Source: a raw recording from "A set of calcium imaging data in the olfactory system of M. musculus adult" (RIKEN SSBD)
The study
In vivo two-photon GCaMP imaging at several levels of the mouse olfactory system, comparing activity during nasal airflow and during odors at several dilutions.

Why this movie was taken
It is one trial of a concentration series that also has blank and benzaldehyde-mixture trials. The mouse is alive and tracheotomized, with artificial sniffing (one cycle per 0.6 s, inferred). The field is olfactory bulb mitral/tufted cells expressing GCaMP3 (brighter when calcium rises), inferred to be their dendrites in glomeruli. Odor: mixture containing valeraldehyde, 1:100 (read from the file label 'Varmix100'; proportions unknown). Stimulus times are not recorded; onset near 55 s is inferred from other sampled trials, and odor end is unknown. Both panels show the same 509 x 24 µm strip, 0.66 µm per pixel. Top: fluorescence in gray, lightly smoothed. Bottom: dF/F against the 48-53 s mean, 4 µm blur: black no change, red +30%, yellow +80%, white +150% or more, blue -25%, cyan -50%. 207 frames, 0.106 s apart, each the mean of 3 scans, cover 48.0-69.8 s of a 73 s recording. No motion or bleaching correction, so tissue shifts can mimic signal. The trial was not chosen for its content and may be uneventful.

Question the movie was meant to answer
Does fluorescence along the strip change during the trial, and if so where, when, in which direction and with what relation to the sniff cycle?

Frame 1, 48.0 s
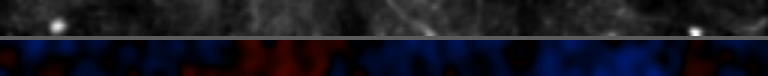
Mitral and tufted cells, the output neurons of the olfactory bulb, are sampled here probably where their apical dendrites branch inside glomeruli. Each glomerulus collects axons from olfactory sensory neurons that share one receptor type, and passes their glutamate signal to its own mitral and tufted cells, while periglomerular and granule cells inhibit them. Calcium entering during spikes and synaptic input brightens GCaMP3, although this sensor takes hundreds of milliseconds to decay and so blurs successive sniffs. Known from other work, airflow alone can drive the bulb, because some sensory neurons are mechanosensitive, and mitral and tufted cells can lock to different sniff phases. Here a pump draws air through the nose, and the valeraldehyde mixture should arrive near 55 s, testing which glomeruli are excited or suppressed on top of that airflow rhythm.

The circuit now appears to be at its pre-odor baseline. Diffuse neuropil patches and a few thin processes carry resting GCaMP3 signal. One patch about 60 µm wide, the size of a glomerulus, sits slightly above its mean, while the patches toward its right sit slightly below. That could reflect glomeruli at different sniff phases, but one frame cannot separate this from noise or tissue movement.

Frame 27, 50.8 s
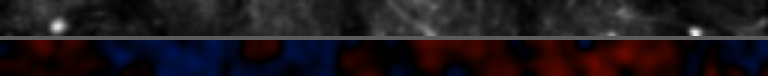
The mitral and tufted cells remain at a pre-odor baseline, with no glomerulus-sized patch holding a raised or lowered calcium signal, but they are already following a regular rhythm that is probably the artificial sniff. GCaMP3 crests in nearly all the patches together at about 48.2, 48.8, 49.4, 50.0 and 50.6 s, one inferred 0.6 s cycle apart, and dips between. The swings are small, roughly 3–8% either side of the mean. The patch that stood above its mean at 48.0 s was simply ahead: it crests about 0.1 s before the central patch in each cycle, and the far-right process is slightly early too. The modest rise in the right-hand patch at 50.8 s is the end of one such crest.

No odor is expected yet, so airflow is the likely drive. Mouse olfactory sensory neurons fire to mechanical stimulation and to odorless air puffs in the nose (PMC7198493), and small timing differences between patches fit glomeruli with different inputs. Pump-linked movement could add to a shared swing, since no sniff record exists, but it would not easily give patches their own timing. Odor responses will need to outlast and exceed this rhythm.

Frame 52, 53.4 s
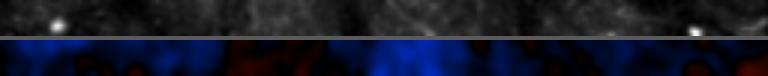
The mitral and tufted cells stay in their pre-odor state, and their airflow-paced rhythm continues without a missed beat. Crests come at about 51.2, 51.8, 52.3–52.4 and 53.0 s in all the main patches, with dips between them. The patches keep their order: the patch left of the central one leads the central patch by about 0.1 s, while the right-hand patch trails it slightly. The size of each beat is less constant. The right-hand patch reaches about 10–12% above its mean at 51.8 and 52.4 s, while the central patch has its largest crest at 51.2 s and smaller ones afterwards.

A rhythm kept by separate patches, each with its own timing, fits mechanosensitive input reaching different glomeruli through the same airflow. The central patch also starts to sink slowly beneath its beats, to about 8% low on average, and the 53.4 s dip of about 13% adds a normal trough to that. It precedes the expected onset, so it is probably not odor suppression. Slow tissue drift remains possible.

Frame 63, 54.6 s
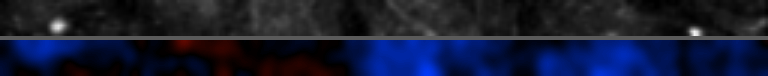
The mitral and tufted dendrites in the central patch crossed by a process have settled into a lower calcium state, beneath an airflow-paced rhythm that continues unchanged. Averaged over each sniff-length cycle, their GCaMP3 signal is about 10–12% below its mean, yet it still crests at 53.6 and 54.2 s and dips at 53.9 and 54.6 s. The right-hand patch behaves alike: it beats at the same moments while its average sinks to about 8% low, so its crest is about 4% above the mean at 53.6 s but 5% below at 54.2 s. The patches left of centre stay near baseline or slightly above, so the decline is not uniform.

Because each beat keeps its usual size, the sniff-timed input is probably intact and only the level beneath it has moved. A little less tonic spiking, for example through periglomerular or granule cell inhibition, could do this. But the decline precedes the inferred odor onset, so spontaneous change or slow depth drift is at least as likely as early odor suppression.

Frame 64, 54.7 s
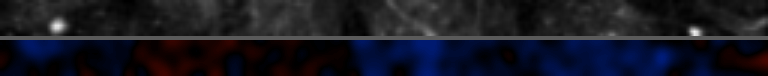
The mitral and tufted dendrites show no odor response yet; they are on the upstroke of another airflow-paced beat. In 0.1 s the central patch crossed by a process rises from about 15% to 6% below its mean, the right-hand patch from about 11% to 6% below, and the far-left dendrites from about 12% to 6% below. The patches left of centre change little and stay slightly above their mean.

The central patch last turned upward about 0.6 s earlier, so the timing is that of the pre-odor rhythm. Moving together across patches that probably belong to different glomeruli fits shared airflow input arriving through mechanosensitive sensory neurons, although a small pump-linked tissue movement could add to it. The lower average level of the central and right-hand patches persists, and its cause remains unresolved.

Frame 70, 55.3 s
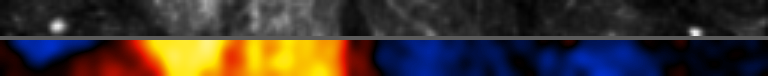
Odor has probably reached the receptors: mitral and tufted dendrites in two neighbouring patches left of centre, probably separate glomeruli, are now strongly excited. The patch beside the central one rises first, by roughly 10–15% at 55.1 s, and reaches about 65% by 55.2 s and 70% by 55.3 s. Its left neighbour is still at baseline at 55.1 s, jumps to about 45% at 55.2 s and passes it with nearly 90% by 55.3 s. The patch that fires first also led the pre-odor rhythm by about 0.1 s, so it may simply be reached earliest in each sniff; different receptors, affinities or input strengths could do the same. The sharp borders, with bright spots and processes staying in place, argue against tissue movement.

The central and right-hand patches touch their mean at 54.8–54.9 s, when the last pre-odor beat crests, and then fall to about 10% low. The strip-wide dip at 55.0 s is the normal trough of that beat, so no inhibition is needed to explain it yet. The next trough-to-crest swing will show whether these patches still receive their sniff-timed input.

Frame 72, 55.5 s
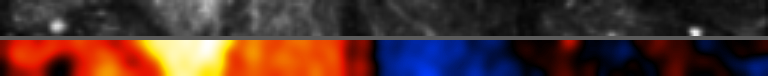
The excitation is spreading through this part of the bulb in sequence, with glomeruli at different stages of what is probably one sniff's response. The dendrites that rose first, beside the central patch, are already losing calcium, from about 70% to roughly 45% above the mean. That fall suggests their input or spiking has dropped sharply, as sniff-timed drive ending or periglomerular feedback would produce. Their left neighbour still climbs, to nearly 120%, and the far-left dendrites, below their mean at 55.3 s, reach about 30%. Opposite trends in adjacent patches support separate glomeruli, probably with different receptor sensitivities or inhibition.

The bright spot at far left barely changes, so it probably does not share the surrounding response. The central patch is due a sniff crest at about this moment, as in every earlier cycle, but sinks instead to about 15% low, while the right-hand patches return to their mean. A missing beat in one patch favours local suppression, perhaps lateral inhibition from the neighbours now firing, over a strip-wide shift. Its depth alone is no greater than a pre-odor trough.

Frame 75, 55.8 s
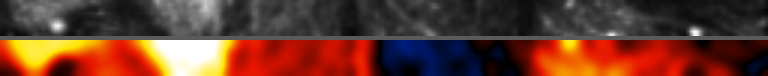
A third region has joined the response: mitral and tufted dendrites in the right-hand patch stay near baseline through 55.7 s, then jump to roughly 30–60% above the mean by 55.8 s. A small process at the patch's upper edge had been climbing since 55.5 s, so some dendrites probably received input before the rest. Because the patch ignites about 0.7 s after the first rise, slightly more than the inferred sniff cycle, it may belong to the next sniff rather than to one sweep of excitation as I suggested. Slower odor access, lower receptor affinity or release from inhibition could explain the delay.

The left neighbour has climbed past 150%, and the upper far-left dendrites reach about 80%. The first responders keep falling, to roughly 25%, without a clear second rise, so adaptation or feedback inhibition probably limits them. The central patch's deficit shrinks abruptly as the right-hand patch rises; weakening inhibition or airflow-timed input are possible, but a small depth shift could contribute.

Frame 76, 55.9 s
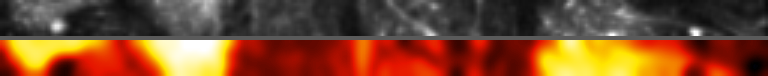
The odor response is now recruiting the central patch, whose mitral and tufted dendrites swing from about 5% below their mean to roughly 20–30% above it within 0.1 s. The process crossing the patch and its bright spots also stand out more clearly. In the right-hand patch, dendrites climb from about 40% to nearly 80%, so both patches are rising within what is probably the second odor sniff. Shared airflow timing could explain this, with late-arriving excitation overcoming the inhibition I proposed for the central patch. That suppression, if real, was brief.

The first responders keep falling, to roughly 15%, which argues against a uniform brightening of the strip and fits adaptation or feedback inhibition. However, a local depth shift that brings the central process into focus could also produce such a fast swing, so this rise needs to persist. The left neighbour has passed its peak and begins to ease, from about 135% to 125%, while the far-left dendrites still creep upward, to nearly 90%.

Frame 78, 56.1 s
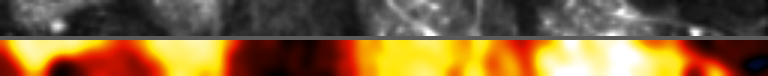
The central patch's mitral and tufted dendrites are now strongly excited: their calcium climbs to roughly 65% above the mean at 56.0 s and about 90% at 56.1 s. This sustained rise, with the crossing process and bright spots holding position, makes the depth shift I raised unlikely. The neuropil between this patch and the right-hand one follows more weakly, to about 65%, perhaps as a partly sampled edge of the same glomerulus. The right-hand dendrites reach about 125%, with parts above 140%.

The first responders meanwhile fall nearly to baseline, so their excitation was transient and did not return with what is probably the second odor sniff. Adaptation or inhibition from newly active neighbours could explain this, but their decline began before those neighbours rose, so the latter cannot be the sole cause. The left neighbour eases to about 100%, while the far-left dendrites reach just over 100%.

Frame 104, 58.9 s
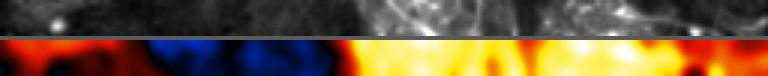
The odor response has split into two modes: some glomeruli hold sustained excitation, renewed at every sniff, while others shut off and fall silent. The central patch's mitral and tufted dendrites climb in sniff-sized steps, with crests of about 90% at 56.1 s, 135% at 56.8 s and nearly 150% from 57.3 s, each followed by a sag of 15–30%. The neuropil beside them steps with them, supporting my guess that it shares their input. The right-hand dendrites rise to about 150% by 56.8 s and then beat in time with the central patch. The far-left dendrites fade from about 100% to 40–60% while beating slightly later, and the far-right process beats about 0.15 s earlier.

The first responders cross their mean at about 56.5 s and settle about 8% low. Their left neighbour empties from about 135% at 55.8 s to baseline by 57.9 s and then also slips about 8% low. Both have lost the beat they showed before odor, so sniff-timed drive no longer moves their calcium. That loss points to true suppression or silent input rather than a dimmer signal. Periglomerular or granule cell inhibition, post-excitatory depression, or sensory neurons silenced by strong odor could all do this. The easing to about 115% at 58.9 s is the trough of one beat.

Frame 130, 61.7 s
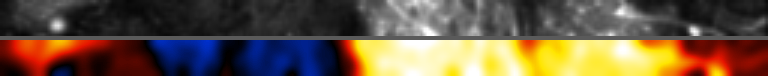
The odor response has settled into a steady pattern, in which every sniff renews the excitation. The central patch's mitral and tufted dendrites crest near 140% at 59.1, 59.7, 60.4 and 61.0 s and sag to about 110–115% between, one inferred cycle apart. The right-hand patch beats with them while its level slowly sinks, from about 130% to 100% at its crests. Odor is probably still driving both, and such deep beats show that GCaMP3 can follow this sniff rate.

Other glomeruli take other phases. The far-left dendrites crest about 0.1 s after the central patch, swinging between about 30% and 50%. The process and neuropil at the far right crest about 0.2 s before it, at about 45%, and are weakest at 59.3, 59.9 and 61.7 s. These delays are wider than before odor, when the far-right led by only 0.05 s and the far-left trailed by 0.03 s, so odor has probably shifted the phase of firing in some glomeruli. Breathing-linked movement would not easily produce patch-specific phases.

The first responders and their left neighbour remain about 8–10% low and show almost no beat, strengthening the case that their drive is blocked or their input is silent.

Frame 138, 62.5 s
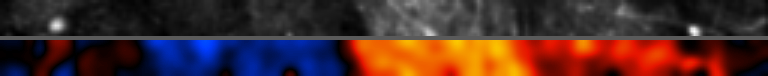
The odor drive is probably ending: mitral and tufted dendrites in all the excited regions step down together, below any trough of the preceding beats. Odor removal would explain this better than a sniff phase, although the offset time is unknown. The right-hand dendrites drop from about 95% above the mean at 61.8 s to 60% at 62.0 s and about 25% by 62.5 s, a smooth fall with no beat left in it. The far-left dendrites sink from about 35% to near baseline, with a small crest at 62.3 s. The central patch falls more slowly, from about 120% to 85–90%, holds there through 62.2 s and then drops to about 50%. That pause comes when a sniff crest is due, so its glomerulus probably still receives some sniff-timed input, perhaps from residual odor.

The left neighbour slips a little further, to about 14% below its mean, and the first responders to about 11%. Their suppression does not lift as their neighbours quieten, so ongoing lateral inhibition gains no support yet; post-excitatory depression or slowly fading inhibition remain possible.

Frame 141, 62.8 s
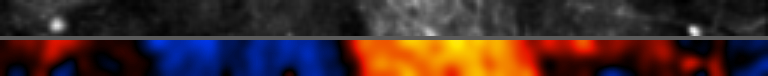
The two glomeruli that sustained the odor response are now separating, which fits odor drive fading at different rates. The right-hand patch's mitral and tufted dendrites lose most of their remaining calcium, from roughly 25% to 10% above the mean, with the lower part at or below baseline. The central patch's dendrites stop declining near 50% and edge up to about 55–60% by 62.8 s, about 0.6 s after their last pause. GCaMP3 decay alone would keep the signal falling, so the central glomerulus probably still receives input with each sniff, perhaps from residual odor acting on more sensitive receptors.

The far-left dendrites brighten at 62.8 s to about 15%, also one cycle after their crest at 62.3 s. The first responders and their left neighbour stay about 12–14% low even as the right-hand patch quietens, so release from its lateral inhibition is not evident; inhibition from the still-active central glomerulus remains possible.

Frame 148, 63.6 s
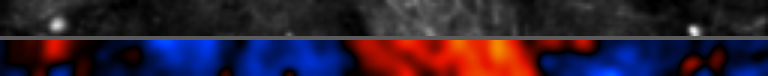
The right-hand glomerulus passes from fading excitation into an undershoot: its mitral and tufted dendrites slide from about 10% above their mean, through baseline near 63.1–63.2 s, to about 8% below on average by 63.6 s. The deficit starts along the patch's lower part, already about 20% low, and spreads upward, while a spot at its upper left edge stays about 20% raised, so not all its processes share it. The slide is smooth, with none of the sniff beat this patch showed before and during odor.

The first responders and their left neighbour also fell low after firing and lost their beat, and remain about 13–16% down. A common sequel to excitation therefore gains support, such as post-excitatory depression or lingering periglomerular or granule cell inhibition. Bleaching or depth drift could deepen these deficits but would not by themselves remove the beat.

The central dendrites fall to about 20–40%. Their decline pauses at 63.2–63.4 s, again about one inferred cycle after the upturn at 62.8 s, so residual odor or airflow probably still drives them with each sniff. The far-left dendrites crest slightly later, at 63.5 s.

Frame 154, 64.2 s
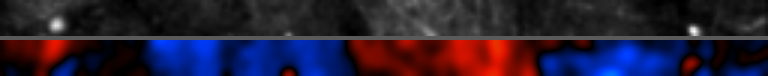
The central glomerulus is still receiving sniff-timed input as its odor response fades. After a slight dip at 63.7 s, its mitral and tufted dendrites regain calcium to roughly 30–40% above the mean by 63.9–64.0 s, then fall to about 10–25% by 64.2 s. This crest follows those at 62.8 and 63.2–63.3 s at about the inferred sniff interval. Residual odor or airflow alone could supply the drive.

The far-left dendrites sink to about baseline at 63.8–63.9 s and rebound to about 20% at 64.1 s, roughly 0.2 s after the central crest, while the far-right process is weakly raised at 63.7–63.9 s, slightly ahead of it. Such offsets fit different sniff phases, though local tissue movement could mimic them.

The first responders and their left neighbour stay about 13–17% low, and the right-hand patch sinks from about 8% to 13% low, none with a visible rhythm. That argues against a strip-wide shift and shows that post-response depression is accompanied by loss of the sniff beat.

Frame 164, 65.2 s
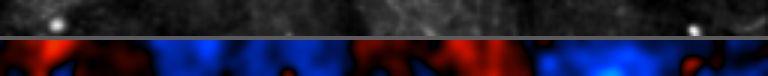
The fading odor response keeps its rhythm, with glomeruli at three different phases of what is probably the sniff cycle. The central patch's mitral and tufted dendrites crest at about 20–30% above their mean at 64.5 s, dip at 64.7–64.8 s, crest at about 12–25% at 65.0 s, and sink to about 5–15% by 65.2 s. The far-right process and neuropil rise about 0.1 s earlier. The far-left dendrites peak about 0.2 s later, at 64.7 and 65.2 s, so they trail by a third of a cycle rather than opposing the central patch.

Before odor the far-left dendrites trailed by only about 0.03 s, so their timing has been delayed, perhaps by weaker input or lingering inhibition. Patch-specific delays are hard to produce by movement, although rhythmic depth movement remains possible.

Each central crest is weaker, so residual drive is probably waning. The first responders and their left neighbour stay about 12–17% low, and the right-hand patch sinks from about 13% to 18% low, all without a clear rhythm.

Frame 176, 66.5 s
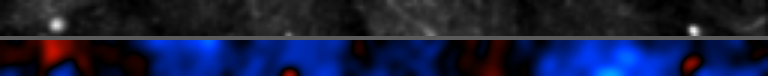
The odor drive to the central glomerulus is nearly spent, while its sniff-timed beat continues around baseline. Its mitral and tufted dendrites crest about 5–7% above their mean at 65.6–65.7 s and about 5% at 66.2–66.3 s, with the neuropil beside them about 10% higher, and dip 5–7% below at 66.0 and 66.5 s. Averaged over a cycle, the main patch is back at its mean by about 66 s, and its beat is again the size it was before odor.

The far-left dendrites crest at 65.2, 65.9 and 66.4 s, about 0.2 s after the central patch, and the far-right process about 0.1 s before it, at 65.6 and 66.1 s. With odor fading, airflow alone may supply this drive through mechanosensitive sensory neurons; pump-linked tissue movement is not excluded.

The first responders stay about 12%, their left neighbour about 16% and the right-hand patch nearly 20% low, with almost no beat, so their depression outlasts the central glomerulus's excitation. Lateral inhibition from it now looks less likely than post-excitatory depression or slow inhibition. Bleaching cannot explain lost beats beside a patch whose beat is intact.

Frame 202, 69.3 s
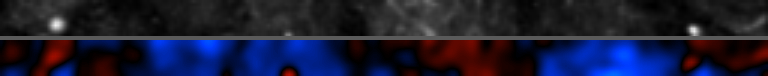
The central glomerulus has lost its steady odor excitation and returned to the airflow-paced beat it had before odor. Its mitral and tufted dendrites crest about 3–8% above their mean at 66.8, 67.5, 68.0, 68.6 and 69.2 s, and dip 4–8% below between. The spacing is regular: the low 68.8 s moment is the start of the trough after the 68.6 s crest. The far-left dendrites crest about 0.2 s later in each cycle, as they have since the odor response faded, and the far-right process slightly earlier.

The first responders stay about 12%, their left neighbour about 16% and the right-hand patch about 20% low, and these three patches hardly beat at all. Their swings before odor were several times larger, so airflow input either no longer reaches them or no longer raises their calcium. Uniform bleaching explains neither this nor the return of the central dendrites to their mean, so lasting post-response depression or slow inhibition is likelier.

Paired increases and decreases beside the bright spots show slow drift of about a micrometre, so some raised signal beside them is displacement rather than calcium.

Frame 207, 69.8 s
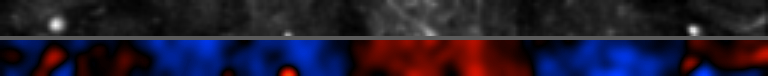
The central glomerulus still follows a rhythm that is probably sniff-timed, even with its steady odor excitation gone. Its mitral and tufted dendrites slip to about 7% below their mean at 69.5 s, then gain calcium across the whole patch, reaching about 12% above by 69.8 s, one inferred cycle after the 69.2 s crest. The far-left dendrites crest at 69.4 s, about 0.2 s after that earlier central crest, and fall by 69.7 s. The far-right process recovers by 69.6–69.7 s, just ahead of the central patch, so the three phases persist. Airflow alone, through mechanosensitive sensory neurons, could supply the drive, although residual odor and pump-linked tissue movement remain possible.

The first responders, their left neighbour and the right-hand patch stay about 10–20% low. The right-hand patch edges up by a few percent in the last frame, too briefly to call recovery. Slow drift could contribute to these deficits, but the missing beat suggests that their depression has not lifted.

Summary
Each glomerulus passes sensory input from one receptor type to its own mitral and tufted cells, while periglomerular and granule cells inhibit them. Calcium entry during synaptic input and spiking brightens GCaMP3 in their dendrites. Before odor (48-55 s) nearly all patches already beat together every 0.6 s, by about 3-8% either side of their mean, with small fixed delays between them.

From 55.1 s, probably as odor arrived, glomerulus-sized patches were recruited in sequence: the first responders beside the central patch, their left neighbour by 55.3 s, the far-left dendrites by 55.5 s, the right-hand patch by 55.8 s and the central patch from 55.9 s. The first responders were near baseline by about 56.2 s and their left neighbour by about 57.8 s; both then went below it and lost their beat. The central and right-hand patches stayed roughly 90-150% raised, renewed at each beat, until about 61.8 s, when drive probably ended. The right-hand patch crossed baseline at about 63.2 s and also stopped beating. The central patch faded through weakening beats, reached its mean by about 66 s and kept beating to 69.8 s.

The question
The movie answers most of it. Where, when and in which direction are clear: early excitation left of centre (55.3 s), later sustained excitation in the central and right-hand patches (58.9 s), then below-baseline signal in patches that had fired (63.6 and 69.8 s). Sharp borders and opposite trends in adjacent patches rule out a strip-wide shift as the main cause. Fluorescence also follows a 0.6 s rhythm matching the inferred sniff cycle, before, during and after odor. The same period appears in the blank and the three other odor trials checked. Patches keep different phases: the far-right leads the central patch by 0.05 s before odor and about 0.2 s during it, while the far-left lag grows from 0.03 s to about 0.2 s afterwards. No sniff record exists, so the link to airflow is an inference, but patch-specific phases and patches that stop beating argue against pump-linked movement as its main source.

Odor causation needs care. The trial labelled blank has no early left response, but its central patch rises about 50% at 55.7 s and its right-hand patch up to about 45% by 57.1 s, fading by about 62 s. Part of the late response here may therefore reflect the valve, an airflow change or odor carried over. The larger, longer response at 1:100 is probably mostly odor.

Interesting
1. Neighbouring patches responded in two modes, brief and early or sustained and late, and the brief mode seems to depend on dose. The patch in the same place as the first responders stayed sniff-locked through odor at 1:2700; at 1:900 it fired briefly, fell silent, then fired again from about 62 to 66 s, probably as odor cleared. Strong odor silencing its sensory neurons, or strong inhibition, would fit. Silencing of sensory neurons by sustained depolarization is known, though mainly in cells lacking OMP, which buffers cAMP (PMC7198493). I am confident of the pattern, less so that each patch is one glomerulus; each dilution is one trial. Imaging sensory axon terminals in the same glomeruli would show whether the silence begins before the mitral and tufted cells.

2. Three patches stayed about 12-20% low after firing, in two of them for over ten seconds, and their beat shrank several-fold. Bleaching is unlikely: the central patch returned to its mean with its beat intact, and the blank trial shows no such deficit in these three patches. Post-excitatory depression, slow inhibition or silenced input is likely; drift of about a micrometre could add to the depth. Strong lateral inhibition was scarce in one study of mouse mitral and tufted cells (PMC6367436), so a local mechanism deserves a test. Local GABA receptor block, with motion-corrected longer recordings, would help.

3. The central patch kept a raised signal for about three seconds after the right-hand patch reached baseline. Residual odor on sensitive receptors, or persistent activity in the circuit, could sustain it; slow calcium clearance alone fits the beats poorly. I am fairly sure of the delay, but unsure of its cause. Measuring odor at the nose, varying dilution and stopping airflow at odor offset would test this.

